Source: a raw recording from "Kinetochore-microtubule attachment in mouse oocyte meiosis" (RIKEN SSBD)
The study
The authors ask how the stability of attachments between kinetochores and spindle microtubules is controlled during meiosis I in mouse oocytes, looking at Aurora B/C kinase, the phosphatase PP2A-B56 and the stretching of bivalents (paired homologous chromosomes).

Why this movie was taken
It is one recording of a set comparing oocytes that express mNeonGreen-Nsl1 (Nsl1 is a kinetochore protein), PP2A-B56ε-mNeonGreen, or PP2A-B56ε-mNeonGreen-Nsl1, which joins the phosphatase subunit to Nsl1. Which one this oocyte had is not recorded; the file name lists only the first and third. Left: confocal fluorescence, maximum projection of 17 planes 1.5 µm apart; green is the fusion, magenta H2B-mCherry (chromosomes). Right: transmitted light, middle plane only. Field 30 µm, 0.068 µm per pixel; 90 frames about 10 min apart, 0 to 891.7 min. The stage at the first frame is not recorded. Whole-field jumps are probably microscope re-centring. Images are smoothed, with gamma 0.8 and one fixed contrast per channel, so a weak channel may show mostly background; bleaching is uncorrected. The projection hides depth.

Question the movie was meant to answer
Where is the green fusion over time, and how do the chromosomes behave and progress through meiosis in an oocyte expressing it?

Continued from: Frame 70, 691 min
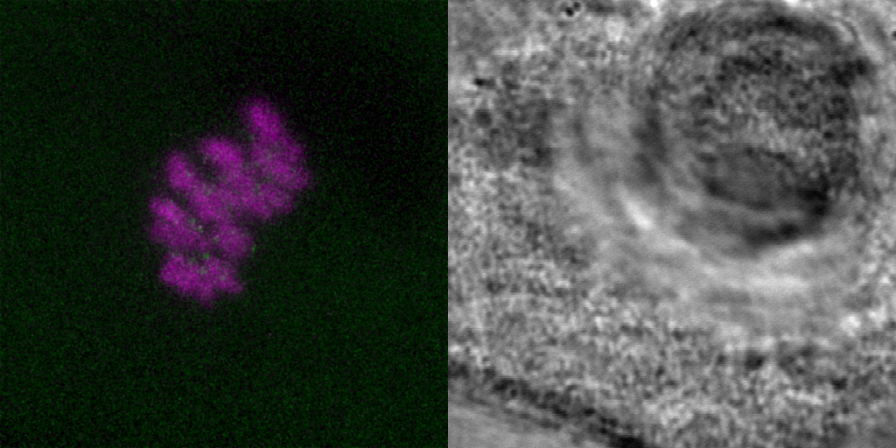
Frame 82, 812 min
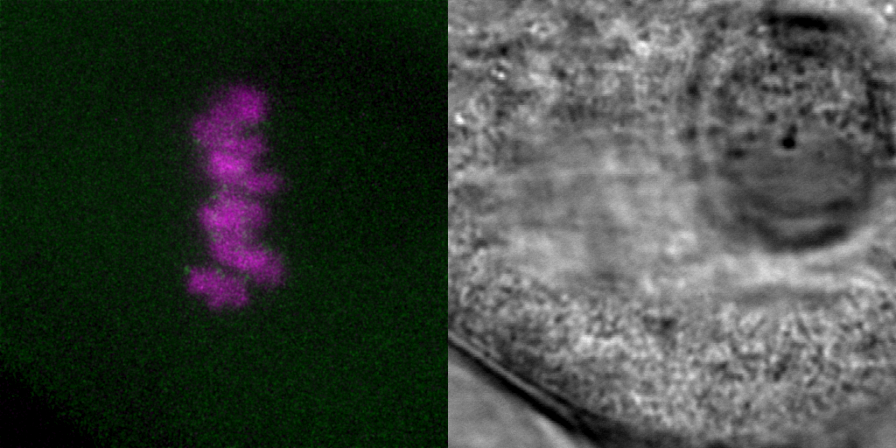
The oocyte appears to have assembled a bipolar meiosis II spindle and aligned its chromosomes at the equator, close to metaphase II. The broad band turns upright and tightens, from about 6–8 µm deep to mostly 4–5 µm by 812 min, while staying about 15 µm long. A granule-free zone with faint streaks extends from one side of the plate, roughly perpendicular to it, probably spindle excluding organelles; the other half may lie under the round body, probably the oil-like droplet.

Alignment is not steady: chromosomes split partly into two files at 731 min but close up by 751 min, so this was not anaphase II. A few still protrude at 812 min. Mouse oocytes normally arrest at metaphase II, with Emi2 restraining APC/C, until fertilised, which would explain a plate that persists without sister separation.

Faint fusion dots remain among the chromosomes, too weak to resolve sister attachments, and the diffuse signal no longer rises. Unlike meiosis I, a recognisable plate does form here.

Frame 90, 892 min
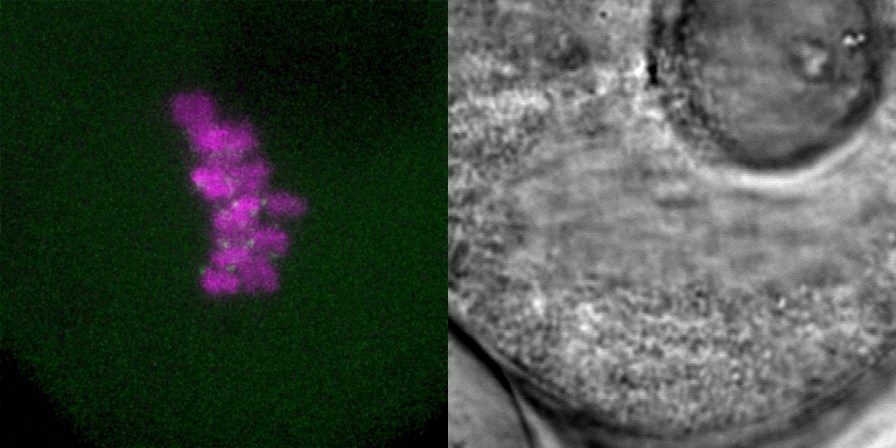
The oocyte holds its chromosomes near the meiosis II equator through the end of the recording, as expected for metaphase II arrest, but attachment forces are still being adjusted. Three chromosomes protruding from the lower end at 822 min rejoin by 842 min, and the plate tightens to about 4–5 µm deep at 852 min. From 862 min it loosens and tilts; by 892 min the upper end leans to one side and one chromosome stands out on the other. Two sister sets do not part, so this is imperfect alignment, perhaps with spindle tilt, rather than anaphase II.

The streaked, granule-free zone now clearly extends on both sides of the plate, strengthening the bipolar spindle reading. Fusion dots remain inside the plate, so some fusion probably still sits at kinetochores, though sister pairs are unresolved.

The round body comes back toward focus as a smooth, sharply bounded disc about 16–17 µm wide, the same width and look as the oil-like droplet of the first hours, and it still excludes the fusion. It is most likely that droplet inside the oocyte, with small mobile inclusions, so its smoothing says nothing about polar body health.

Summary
Meiosis I separates paired homologues: kinetochores capture microtubules, bivalents bi-orient and align, and cohesin cleavage lets homologues part. At 0 min the oocyte is in prophase I, with an intact nucleus. The envelope breaks down between 30 and 40 min, the nucleolus dissolves, and bivalents individualise by about 90 min. They spread into a ring by 120–190 min, probably on the surface of a microtubule ball, with many kinetochore pairs facing inward. From 240 to 311 min most turn to one axis, and some stretch and relax repeatedly, suggesting a bipolar spindle whose attachments still change. Bivalents form only a broad band by 341 min. Homologues probably separate at 421–431 min, about 6.5 h after breakdown, though the view then shifts. One set compacts at 481–501 min and disperses; a second set, seen briefly at 541–561 min beyond a probable cell edge, is probably in the first polar body. The oocyte's set congresses from about 600 min and forms a meiosis II plate by 812 min, which loosens slightly but shows no anaphase II. The spindle is inferred, because microtubules are unlabelled.

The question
The movie answers this partly. The fusion lies in nucleolar patches and round nuclear bodies at 0 min, probably chromocentres, then at kinetochores from 50–60 min. The kinetochore signal about doubles from 70 min to its peak near 321–331 min, while the diffuse signal falls almost to nothing. It is still clear at 431 min, then drops about fivefold at 441–471 min, although H2B-mCherry holds, and partly returns from about 511 min. In meiosis II the dots stay faint, and diffuse cytoplasmic signal rises again. Three other oocytes of the set, also unidentified, show a similar rise, a drop at the first division and a partial return, so this cycle is not peculiar to this oocyte. Chromosomes bi-orient gradually and probably enter anaphase I without a tight plate (421–431 min); later compaction, a second set and a new plate support completed division. The frames at 441–451 min leave segregation accuracy unknown. With the fusion unidentified in every oocyte compared, no effect of tethered PP2A-B56 can be concluded.

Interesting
1. Anaphase I begins from a deep, unaligned band of short bivalents, mostly 2.5–3 µm until 411 min; in one other oocyte of the set many stretch to about 5–6 µm before dividing. Weaker pulling, a differently formed spindle or premature stabilisation could explain this. I am moderately confident of the difference, less of its cause. Imaging Mad2 with labelled microtubules, and testing cold-stable attachments in both fusions, would help.

2. One pair of small bodies stays 2.0–2.5 µm apart for over an hour without steadily parting (281–341 min). It could be a bivalent with a distal chiasma, or two univalents. I am unsure. Fixed spreads with MLH1 counts before maturation, or chromosome paint with a cohesin stain at this stage, could distinguish them.

3. The fusion falls at kinetochores during anaphase I and returns only weakly for meiosis II. Outer kinetochore proteins leave and reload between divisions in mouse spermatocytes (PMC2652116), but bleaching, depth and overlapping chromosomes could exaggerate the loss here. I am fairly confident of the fall, less of how complete it is. Staining endogenous Nsl1 and CENP-C at timed stages would tell.

